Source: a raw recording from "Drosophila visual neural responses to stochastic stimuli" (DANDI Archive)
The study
The authors alter ion channel expression in single cell types of the fly's motion-detection circuit and ask how the timing of excitatory and inhibitory inputs relates to the speed tuning of the direction-selective T4 and T5 cells. Tm3 is one of the excitatory medulla inputs to T4 (light edges).

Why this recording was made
It is one of many two-photon recordings made during visual stimulation; other files show Tm3 with RNAi against cacophony or slowpoke. This fly is a female control, no manipulation listed. Single panel: GCaMP6f in Tm3 axons in the optic lobe of a living fly, brighter when calcium rises. The clip lasts 59.69 s (195 frames), from late in the recording (raw frames 10325-11104 of 11369), 4 raw frames averaged per frame, about 0.31 s apart at the stated 13 Hz (the series header says 3 Hz, taken as an error). Stimulus timing and scale are not stored. Contrast is fixed; bleaching is not corrected. Frames were already motion-corrected, and 146 strongly shifted raw frames were moved back, so black margins and jumps are artefacts. Horizontal stripes or uniform flicker are probably stray stimulus light. The clip was not chosen for its content and may be uneventful.

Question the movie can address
Does fluorescence in the Tm3 axons change over the minute, where and when, and can any change be told apart from movement, focus change, bleaching or stray light?

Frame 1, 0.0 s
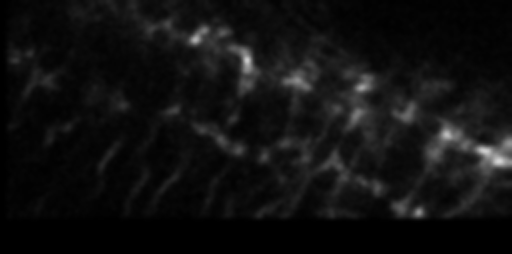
Tm3 neurons are columnar cells that carry brightening signals through the fly's medulla. In earlier work, light hyperpolarizes the lamina neuron L1 and its inhibitory glutamate release falls, but Tm3's depolarization does not rest on that synapse alone: GABA receptors and parallel routes also shape the response (PMC6845231). Voltage-gated calcium channels probably then open in Tm3, and the entering calcium drives acetylcholine release onto targets that include T4 dendrites in medulla layer M10. Tm3 also sends an axon on to the lobula. T4 compares excitatory and inhibitory inputs arriving with different timing, so the channels that shape Tm3's calcium signal could affect speed tuning. This control fly shows the unmanipulated state, with cacophony (a calcium channel) and slowpoke (a calcium-activated potassium channel) left intact.

GCaMP6f here outlines repeated Tm3 processes: two staggered rows of swellings, probably synaptic varicosities in separate layers, joined by slender neurites, some continuing beyond the lower row. The swellings outshine the thin neurites, most strongly in a cluster at one end of the upper row. That could reflect higher calcium there, but also more indicator, more membrane in the focal plane or overlapping arbors. One frame cannot separate resting from active terminals; a calcium response would need to rise and decay in these swellings while their shape and position hold.

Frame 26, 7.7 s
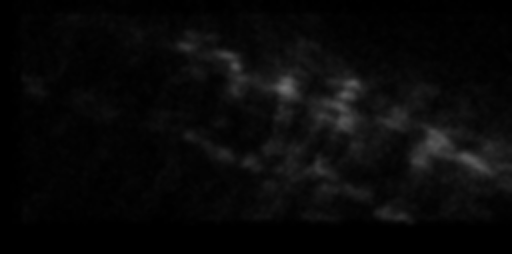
The Tm3 axons probably lower and raise their calcium several times here, because the signal changes while the arbor stays in place and not all columns follow. At 2.5 s the curved, central and far-end terminals lose about a third of their signal and regain it within 0.3 s, while the outermost varicosities do not dip and the array hardly moves. Defocus, bleaching and uniform stray light would not produce so quick and selective a dip.

From 4.3 to 5.5 s both layers fade together, to roughly a third of their earlier brightness in the curved and central terminals. The outlines persist and displacement is slight, so falling calcium is the likelier cause, although a small focus change could add. Darkening of a wide visual field could do this by restoring inhibition onto many Tm3 cells at once. At 7.1 s the central terminals more than double, with the forked neurite and lower-row beads beneath them, while the outermost varicosities barely change. That local rise fits depolarization of a few neighbouring columns.

By 7.7 s the brain has moved clearly and outlines smear, so the dimming in that last frame cannot be assigned to calcium alone.

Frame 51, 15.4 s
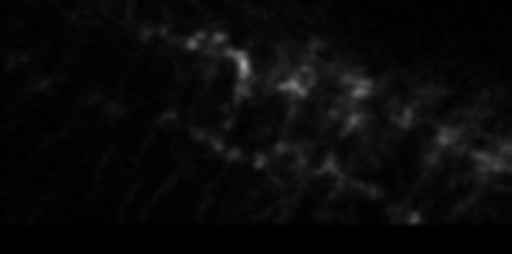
The Tm3 array regains a raised calcium state and then fluctuates in it, with most columns rising and falling together. The recovery starts at 9.5 s, while the brain is still displaced: the curved and central terminals brighten by about half and the outermost varicosities do not. It is completed by 9.8 s, when the tissue also moves back, so focus may add to that last step. The return argues against bleaching as the cause of the earlier loss.

From 9.8 to 14.2 s the arbor barely moves, yet its terminals still vary by about 10–20% around their mean, with a shared peak at 12.9 s that is strongest at the far end and in the curved terminal. Such variation in a stable plane is best explained by calcium. Between 14.2 and 14.8 s all columns lose about half their signal. The curved and central terminals then partly recover by 15.1–15.4 s, while the far end stays low and the outermost upper varicosities rise only slightly. Tm3 cells sample different parts of visual space, each pooling more than one column (PMC6338461), so changing light that is partly shared and partly local could drive this pattern. The stimulus is unknown.

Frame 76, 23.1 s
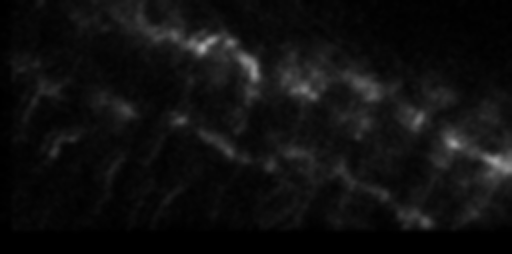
The Tm3 array rises and falls in calcium at least three times here, each time with a different balance of columns. After a dimmer stretch in which the brain also shifts, the curved terminal leads at 19.1 s and most columns in both layers brighten by 19.4–19.7 s, then fall by 20.3 s. At 20.6 s the far-end terminals brighten by more than half, with smaller rises elsewhere and no displacement, and drop again within 0.3 s. A brightening centred on neighbouring columns and spanning both layers fits depolarization opening calcium channels along those axons.

The brain then shifts at 20.9 s, which brings fine neurites beyond the outermost columns into clearer view. At 21.2–21.5 s, with the tissue in that new position, nearly all columns brighten and the outermost upper varicosities more than double, so this shared rise is more than movement. It fades by 21.8 s. At 23.1 s both ends of the array brighten by about a third in the same position while the curved and central terminals hold steady, a local change that also favours calcium. Repeated recovery argues against bleaching, and a changing visual scene is the likeliest guess for the cause.

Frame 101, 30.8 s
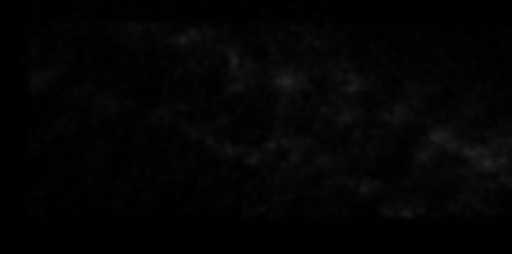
The Tm3 population fires one strong, nearly synchronous calcium rise and then falls to a low, steady level. At 24.3 s terminals in both layers brighten, first at the far end and in the outermost columns. By 24.6 s the central columns have caught up and are the brightest, so the whole array rises within about 0.3 s. Such near-synchrony fits a brightening across a wide part of visual space better than a slowly moving edge.

All columns then decline together, most of the loss occurring within about 1 s, and both ends lead the central columns slightly. By 26.5 s the array is nearly steady. Terminals keep their layout during the fall, and the exponential course is compatible with closing channels, pumps clearing calcium and GCaMP6f unbinding, which other work puts at 1–5 per second at 20 °C (PMC5138832).

The faint arbors hold steady from 27.7 to 30.2 s, with the curved terminal and far-end cluster still recognizable. A brain shift at 30.5–30.8 s blurs the outlines but hardly changes the terminals' brightness, so displacement alone does not set this low level. Reduced excitation of Tm3 is the likeliest cause.

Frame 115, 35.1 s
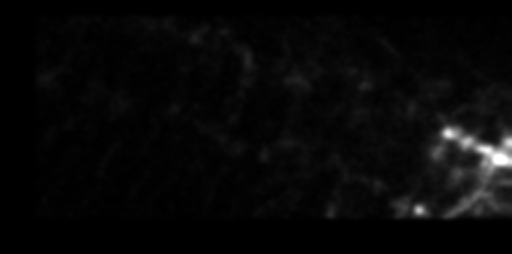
The Tm3 columns at the far end probably undergo a strong local calcium rise after a long quiet state. From 31.4 to 34.5 s the whole population stays dim, yet the curved terminal and lower-row beads are recognizable, so defocus alone still explains this low state poorly. Between 34.5 and 35.1 s the far-end varicosities brighten many-fold along the same oblique row, as do a lower-layer bead and the branching neurites below. The curved and central terminals stay dim. GCaMP6f can rise this fast, and a light increment in the patch of visual space these columns sample would depolarize them and open calcium channels along the axon.

Such selectivity argues against bleaching or a field-wide light change. The brain also shifted just then, however, and fine branches not seen before appear both there and in the lower row, so a tilt into a brighter plane, or local recovery of collected light, may contribute. Decay with stable outlines would favour calcium.

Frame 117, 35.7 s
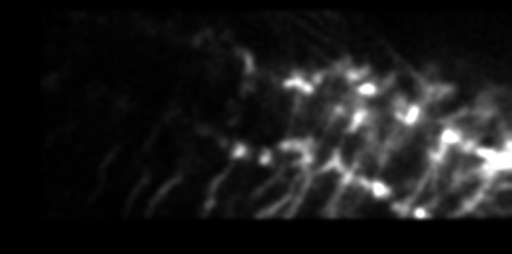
The Tm3 columns probably switch on one after another, as a calcium front crosses the array from the far end toward the curved terminal in about 0.6 s. At 35.4 s the neighbouring lower-row beads and branches brighten, with weaker upper-layer signal. By 35.7 s the central terminals in both layers are bright, while the curved terminal is only starting and upper terminals beyond it stay dim. Slanted neurites below the lower row also light up further along, so the front roughly follows the tilt of the columns.

Because neighbouring Tm3 cells view neighbouring points in space, a bright edge sweeping past the eye would depolarize them in this order; the stimulus is unknown, so that remains a guess. Swellings and a forked neurite, already faint at 35.1 s, brighten in nearly the same places. This weakens my earlier tilt explanation, although a progressive focus change could still add to the clearer branches. Bleaching or uniform stray light cannot produce this sequence.

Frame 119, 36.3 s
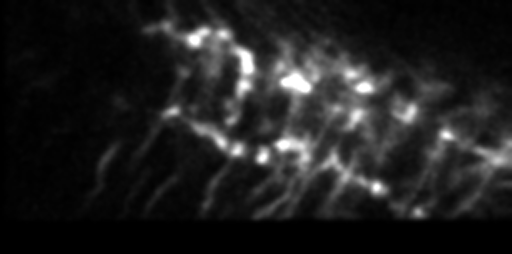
The calcium front keeps crossing the Tm3 array, and the columns it reached first are now recovering behind it. The curved terminal brightens strongly by 36.0 s. The upper varicosities beyond it, only faint then, are bright by 36.3 s, along with the outermost lower-row swelling and its descending neurite. Both layers of a column light up at nearly the same time, as expected if depolarization opens calcium channels along the whole axon.

Meanwhile the far-end cluster and its lower-layer beads dim clearly, though their outlines and branches stay sharp at 36.3 s. This is the decay with stable shape that I said would favour calcium. Opposite changes at the two ends rule out bleaching or uniform stray light, and make a progressive tilt unlikely. Doubled outlines at 36.0 s suggest movement during averaging.

The brief activity probably reflects each column's excitation passing, with potassium currents closing the calcium channels and pumps clearing calcium; slowpoke may contribute, but this control cannot show that. A moving bright edge remains the likeliest guess.

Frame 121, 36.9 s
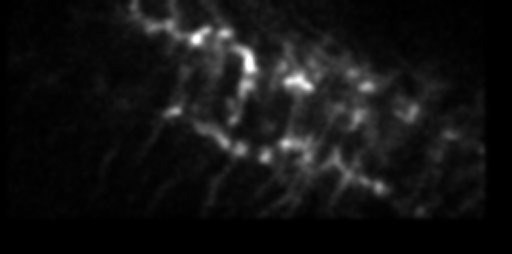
The Tm3 array is now mostly recovering: calcium falls behind the front, and the columns excited first have lost the most. At the far end, varicosities and the branched strand dim through 36.6 s and are faint by 36.9 s, though part of that strand leaves the imaged area. Central terminals fade partway, while the curved terminal and its upper-layer neighbours fade least. The outermost upper varicosities and the thin processes ascending above them are the last to rise: they are still gaining at 36.6 s while most of the array dims, then begin to fall by 36.9 s. Their place at the end of the sequence suggests the front reaching them, although a small focus change could also help expose such thin processes.

Stable outlines and a decline graded in the order of activation support pumps and diffusion clearing calcium as its channels close. The fine neurites below the lower row fade a little sooner than the swellings above them, without disappearing. Their high surface-to-volume ratio could speed clearance, but they also start dimmer, so a slight loss of focus remains possible.

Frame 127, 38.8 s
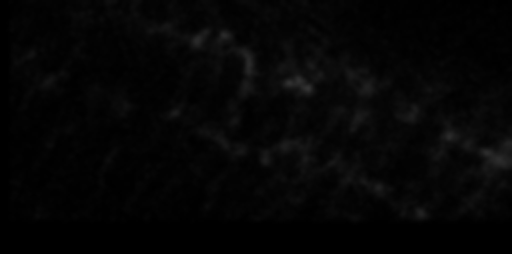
The Tm3 array returns to its low-calcium state, completing a transient that began near 35 s. From 36.9 s, terminals in both layers dim smoothly while keeping their outlines. The curved and central terminals lose about half their brightness by 37.5 s and most of it by 38.2 s, then level off. The fall is close to exponential, with a time constant near 0.6 s, as expected if calcium channels have closed and pumps clear calcium at a rate partly set by GCaMP6f's own unbinding. Blurring from 37.8 to 38.5 s adds to the loss, but by 38.8 s the upper-row swellings are crisper without recovering, so defocus alone is unlikely.

Recovery keeps the order of activation. Far-end columns fell to half their peak about 1 s before the curved terminal and the outermost columns, a stagger similar to that of their rise, so each column seems to run through the same response at its own time. The ascending processes, last to rise, also fall last, which fits calcium entering them as the front arrived. The far-end columns re-enter the imaged area by 37.8 s and stay dim, though they are among the clearest structures left.

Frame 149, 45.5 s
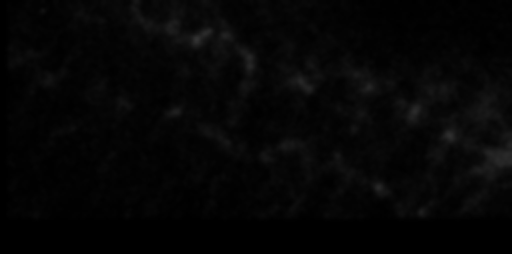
The Tm3 population stays in its low-calcium state until the very end of this interval. After a small further loss by 40.0 s, terminals in both layers hold steady within about 5% through 44.9 s, and the curved terminal, central varicosities and far-end strand stay recognizable. Clearance is therefore essentially complete, and the terminals probably rest with few calcium channels open while pumps balance the leak. The level matches the one before the transient, so this dim state is best read as the array's baseline. The stimulus could still be setting that baseline by keeping Tm3 inhibited.

At 45.5 s the outermost columns begin to brighten. Their upper varicosities and a lower-row bead roughly double within 0.3 s, and a swelling between the central and far-end columns gains by about a third, while the curved and central terminals barely change. Because the gain is selective and spans both layers, a calcium rise in those columns is likelier than a focus shift, although an upper process and a broader far-end strand appear at the same moment, so a small focus change may contribute.

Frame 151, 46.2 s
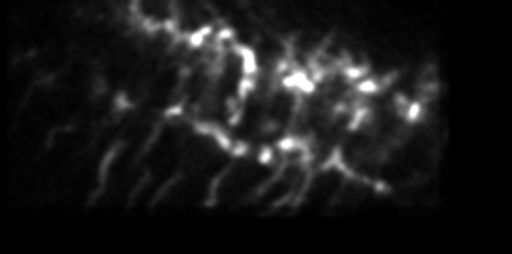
The Tm3 array fires a second calcium transient, and its main front now runs opposite to the one near 35 s. By 45.8 s the upper varicosities beyond the curved terminal are already near their peak and the curved terminal is strongly bright, with nearby lower-row swellings, while the central terminals are only beginning to rise. By 46.2 s the central terminals in both layers and their slanted neurites brighten strongly, the curved terminal gains further, and the outermost columns change little. A bright edge moving the other way would depolarize these columns in this order. Individual Tm3 cells are thought to signal brightening in either direction, leaving T4 to extract direction from input timing.

One swelling between the central and far-end columns is also bright by 45.8 s, ahead of the columns on either side that the front has yet to reach, so a single clean sweep does not fit everything. Part of the far end leaves the imaged area. The brain shifts too, but known swellings and the forked neurite reappear in place. The sites that brightened first, at 45.5 s, lead again here, so that change was the transient's onset.

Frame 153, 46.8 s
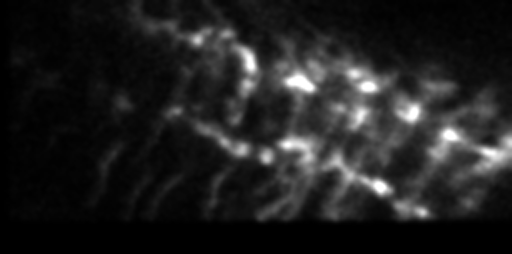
The calcium front reaches the far end of the Tm3 array while the columns that fired first recover, completing a crossing opposite to the one near 35 s. The lower-row bead at the end of the forked neurite brightens strongly by 46.5 s, and beads beyond it follow by 46.8 s, together with the far-end upper-layer strand. Part of that strand's sudden appearance is tissue returning to the imaged area, but the bead was already in view, so its rise is not an edge artefact.

At the other end, the outermost upper varicosities, the outer lower-row swelling and its descending neurites dim most, the curved terminal less, and central terminals stay bright. Stable outlines and opposite changes at the two ends favour calcium over bleaching, stray light or simple defocus. Channel closure and pumping probably follow each column's excitation, as before. A bright edge moving the reverse way is now a stronger guess, although the swelling near the far end that was bright by 45.8 s still breaks the order.

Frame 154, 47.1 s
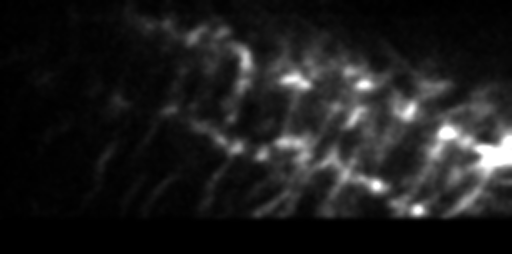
The calcium front is now concentrated in the last Tm3 columns at the far end, while the rest of the array recovers behind it. Within 0.3 s the far-end upper-layer strand, already in view at 46.8 s, brightens until it saturates, so its rise is a response and not just tissue re-entering the imaged area. Its true peak is hidden. A descending neurite below it also becomes visible, as expected if depolarization opens calcium channels along the axon, though a small focus change could help expose so thin a process. The neighbouring upper swelling and the outermost lower-row bead also gain signal.

Meanwhile the curved terminal and the lower-row beads beneath it dim further, and central terminals now begin to fade with their shapes largely kept. Recovery thus follows the order of activation, as in the first crossing, which strengthens the case for a reversed bright edge, still a guess without stimulus timing. The stronger far-end signal could reflect greater excitation, more indicator or overlapping arbors.

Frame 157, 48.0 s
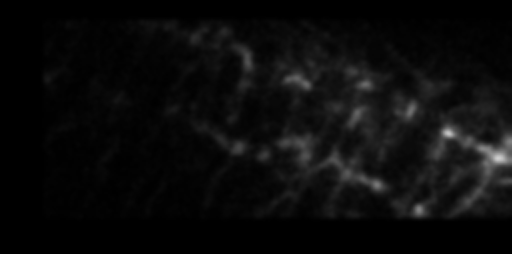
The Tm3 array recovers from its second calcium transient, and the last columns to respond, at the far end, are now recovering too. Their upper-layer strand is still saturated at 47.4 s, but by 48.0 s it resolves into a chain of varicosities with a dimmer descending neurite. Because saturation hid the peak, its true early decay rate is unknown.

Central terminals in both layers lose well over half their brightness within 0.9 s, and the curved terminal and its neighbours approach their earlier low state. Recovery is staggered like the rise: the outermost columns passed half their peak near 46.8 s, the central ones near 47.4 s and the far end near 47.8 s. Each column therefore seems to switch on, then clear its calcium, on its own schedule, with a similar decay of about 0.6 s. No separate field-wide darkening is needed to explain the decline.

Defocus explains the loss poorly: two fine neurites below a far-end varicosity separate more clearly at 47.4 s while the signal falls, and the forked neurite keeps its shape. Calcium channels have therefore probably closed, leaving pumps to clear the calcium, with GCaMP6f's own decay slowing the visible fall.

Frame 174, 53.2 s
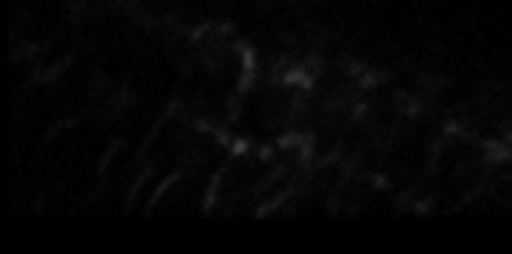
The Tm3 array completes its second recovery, rests in a low-calcium state for about three seconds, and then begins another rise in the columns around the curved terminal. The far-end strand loses most of its signal by 48.9 s, when blur adds to the fall, but it stays dim after outlines sharpen at 49.8 s. Calcium has therefore probably been cleared there too. The array returns to the same low level as after the first crossing, which supports reading this state as baseline.

By 53.2 s the curved terminal and the central terminal beside it brighten by about half, a lower-row bead beneath them nearly triples, and the slanted neurites below gain even more. The outermost upper varicosities barely change and the far end gains nothing. Bleaching or uniform stray light would not spare both ends this way. A tilt into focus could help expose the neurites, but the brain had shifted further at 51.1 s without any terminal brightening, so local depolarization opening calcium channels in both layers is the likelier cause. Spread to neighbouring columns would strengthen that reading.

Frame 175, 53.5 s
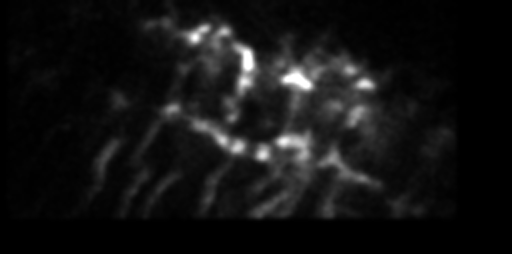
The Tm3 array fires a third calcium transient, centred so far on the curved and central columns. Within 0.3 s the curved and central terminals brighten until parts of them saturate, with the lower-row beads beneath them, the forked neurite and a neurite joining the central column's two layers. The swellings gain many-fold in place and the slanted neurites below keep rising with them. Calcium channels opening along these axons fit this better than a tilt or uniform stray light, and the columns that led at 53.2 s are the brightest now, so that change was the onset.

The signal falls off on both sides. The outermost upper varicosities are only partly risen, the bead at the forked neurite's end is modestly brighter, and the far-end upper swelling and last lower-row bead are still close to baseline. The activity therefore started within the array and has yet to reach the far end, which argues against a synchronous response to wide-field brightening. This start differs from the second crossing, which began in the outermost columns. A large brain shift has moved the far-end strand out of the imaged area, so its response cannot be read here.

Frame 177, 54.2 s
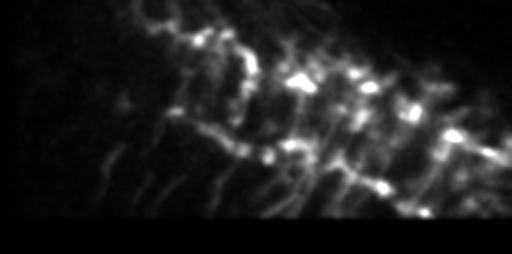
The third calcium transient spreads across the Tm3 array, mainly toward the far end. The bead at the end of the forked neurite brightens strongly by 53.8 s. A far-end upper swelling and the last lower-row bead are moderately bright then, and the strand beyond them is just rising; the swelling saturates in part by 54.2 s and the strand follows. These sites were near baseline at 53.5 s, so they respond a few tenths of a second after the curved and central columns. Movement during averaging doubles outlines at 53.8 s, yet the continued rise afterwards favours calcium entry through opening channels in both layers.

On the other side, the outermost upper varicosities and the thin processes ascending above them also rise after the curved terminal, peaking at 53.8–54.2 s. The front therefore seems to spread both ways from the curved and central columns, with the longer run toward the far end.

Behind it, lower-row swellings beneath the curved terminal and the outermost descending neurites dim, probably as calcium begins to clear, while the curved and central upper terminals stay bright. Another moving bright feature is the likeliest guess, but one entering this part of visual space at a different place from the second.

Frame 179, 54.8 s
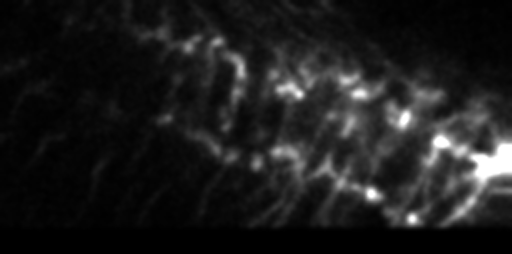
The third calcium front is now concentrated in the far-end Tm3 columns while the rest of the array recovers behind it, ending as the second crossing did. By 54.5 s the far-end strand saturates into one broad mass, and a thick neurite descending from it brightens in a site that held only a faint spot at 54.2 s. Tissue movement brings more of this end into the imaged area, but the strand's near part and that site were already in view, so calcium probably rises along these axons. The neighbouring far-end swelling stays near its peak while all columns behind it fall, arguing against a general tilt. Saturation hides the peak and merges any separate arbors.

The outermost columns and lower-row beads beneath the curved terminal dim most, central upper terminals less, and the last columns least. Channel closure and pumping behind the front fit this graded recovery. Faint processes beyond the outermost columns begin to emerge meanwhile as the tissue shifts, so a slight focus change may contribute. The same final direction as in the second crossing is consistent with a repeated moving bright feature, although the starting columns differed.

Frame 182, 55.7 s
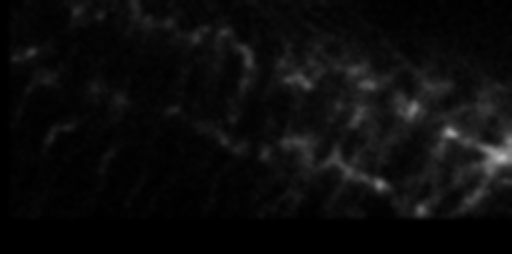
The Tm3 array recovers from its third calcium transient, and the far-end columns, last to respond, are now falling too. Their strand is still saturated at 55.1 s, but by 55.7 s it resolves into a dimmer branch point with its thick descending neurite. Tissue movement carries part of this end out of the imaged area, yet the branch point and the upper swelling beside it stay in view and lose signal.

The curved and outermost columns pass half their peak near 54.7 s, the central ones between 54.9 and 55.1 s, and the far end near 55.3–55.4 s, so recovery again follows the order of activation along the path to the far end. Blurred, doubled outlines at 55.4 s add to the loss, but the forked neurite is crisp again at 55.7 s without recovering, so closing calcium channels and pumping remain the better explanation. The far end is still brightest.

Faint processes beyond the outermost columns instead roughly double between 54.2 and 55.4–55.7 s. A focus change is possible, because the tissue shifts at the same time, but they stay bright at 55.7 s after it has moved back, so a weak, late calcium rise in those columns is also plausible.

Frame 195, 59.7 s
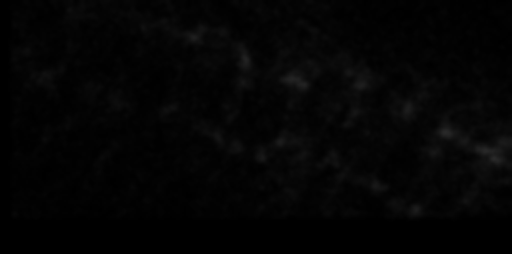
The Tm3 array completes its third recovery and ends the clip in a low-calcium state, with no fourth front. Terminals in both layers lose much of their remaining signal by 56.3 s, fall further by 56.9 s, then change little after 57.8 s. The far-end branch point follows this course slightly later, and its thick descending neurite fades almost to nothing. The forked neurite is still crisp at 56.3 s as it dims, so blur is not the main cause. Pumps clearing calcium after channel closure, with GCaMP6f's slow unbinding, fit this fast fall and slow tail.

Faint processes beyond the outermost columns, which had just gained signal, also fade by 56.3 s, at a pace similar to the rest of the array. That fits clearance of a weak calcium rise as well as it fits a focus change reversing.

The terminals settle within a few percent of the resting level seen between the transients, so bleaching leaves no detectable mark over the second half of the clip, and it could not produce three ordered rises and recoveries. Those are most likely calcium responses to moving light; without stimulus timing, that cause stays a guess.

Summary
Tm3 cells report brightening in their own patches of visual space, each pooling more than one column (PMC6338461). In earlier work, light reduces L1's glutamatergic inhibition, and GABA receptors and parallel routes also shape the response (PMC6845231). Tm3 then depolarizes, and calcium entry drives acetylcholine release onto T4. From 0 to 25 s the Tm3 terminals were often three to six times brighter than at rest and fluctuated, mostly together but with local differences, ending in a strong, nearly synchronous rise at 24.6 s. From about 26.5 s the array stayed at a low, steady baseline.

Three transients followed, taking many terminals to at least ten times their resting brightness. From about 35 s, calcium crossed from the far-end columns to the curved terminal and beyond within about 1.3 s. From 45.5 s it crossed the other way, starting in the outermost columns. From 53.2 s it started in the curved and central columns and spread mainly to the far end, reaching the outermost columns slightly late. Both layers rose close together, as expected if calcium channels open along the axon, and columns recovered in the order of activation, with a decay of about 0.6 s. Moving bright features with different paths are the likeliest guess. The array ended dim at 59.7 s.

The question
The movie answers largely. Tm3 fluorescence clearly changes, and three episodes (34.8–38.8, 45.5–48.9 and 53.2–57.8 s) are best explained by calcium. Known varicosities brighten many-fold in column order, while opposite ends change in opposite directions (36.3, 46.8 and 54.2 s). Bleaching, uniform stray light or simple defocus cannot produce this, and saturation hides only some peaks. Many earlier changes are probably calcium too: between 9.8 and 14.2 s the arbor hardly moved yet its terminals varied, the dip at 2.5 s spared the outermost columns, and in the quiet state shifts as large as most of the earlier ones left the terminals almost unchanged. The changes at 7.7–9.8 s and around 18 s, where movement was large, stay uncertain. Resting brightness did not fall measurably from 31 to 60 s, so bleaching is negligible there. Without stimulus timing, the cause stays unknown, and one control fly cannot show what cacophony or slowpoke does.

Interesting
1. Columns recover in the order in which they were excited, spread over about 1.1–1.2 s, much as the rises were in the first two crossings. Each column thus seems to give a similar brief response at its own time, with no need for a shared switch-off. The decay of about 0.6 s lies within the range of GCaMP unbinding (1–5 per second at 20 °C, PMC5138832), so the true calcium fall may be faster. I am fairly sure of the pattern; brief local flashes and a faster indicator would test the cause.

2. Tm3 alternates between a fluctuating raised-calcium state and a quiet baseline broken by large ordered transients. Another control Tm3 recording also shows large rises from a low baseline, in changing regional order, and weaker fluctuating epochs, so this is not peculiar to one fly. Different stimulus epochs are the likeliest guess; behavioural state is another. Aligning traces to stimulus and behaviour, with a calcium-insensitive second label, would test it.

3. One swelling between the central and far-end columns was already bright by 45.8 s, ahead of its neighbours, but in the first and third transients it rose in its expected place. A fixed displaced receptive field therefore explains it poorly; a second stimulus feature or spontaneous activity is likelier. I am unsure, since the brain moved then. Receptive-field mapping over repeated sweeps would show whether it recurs.

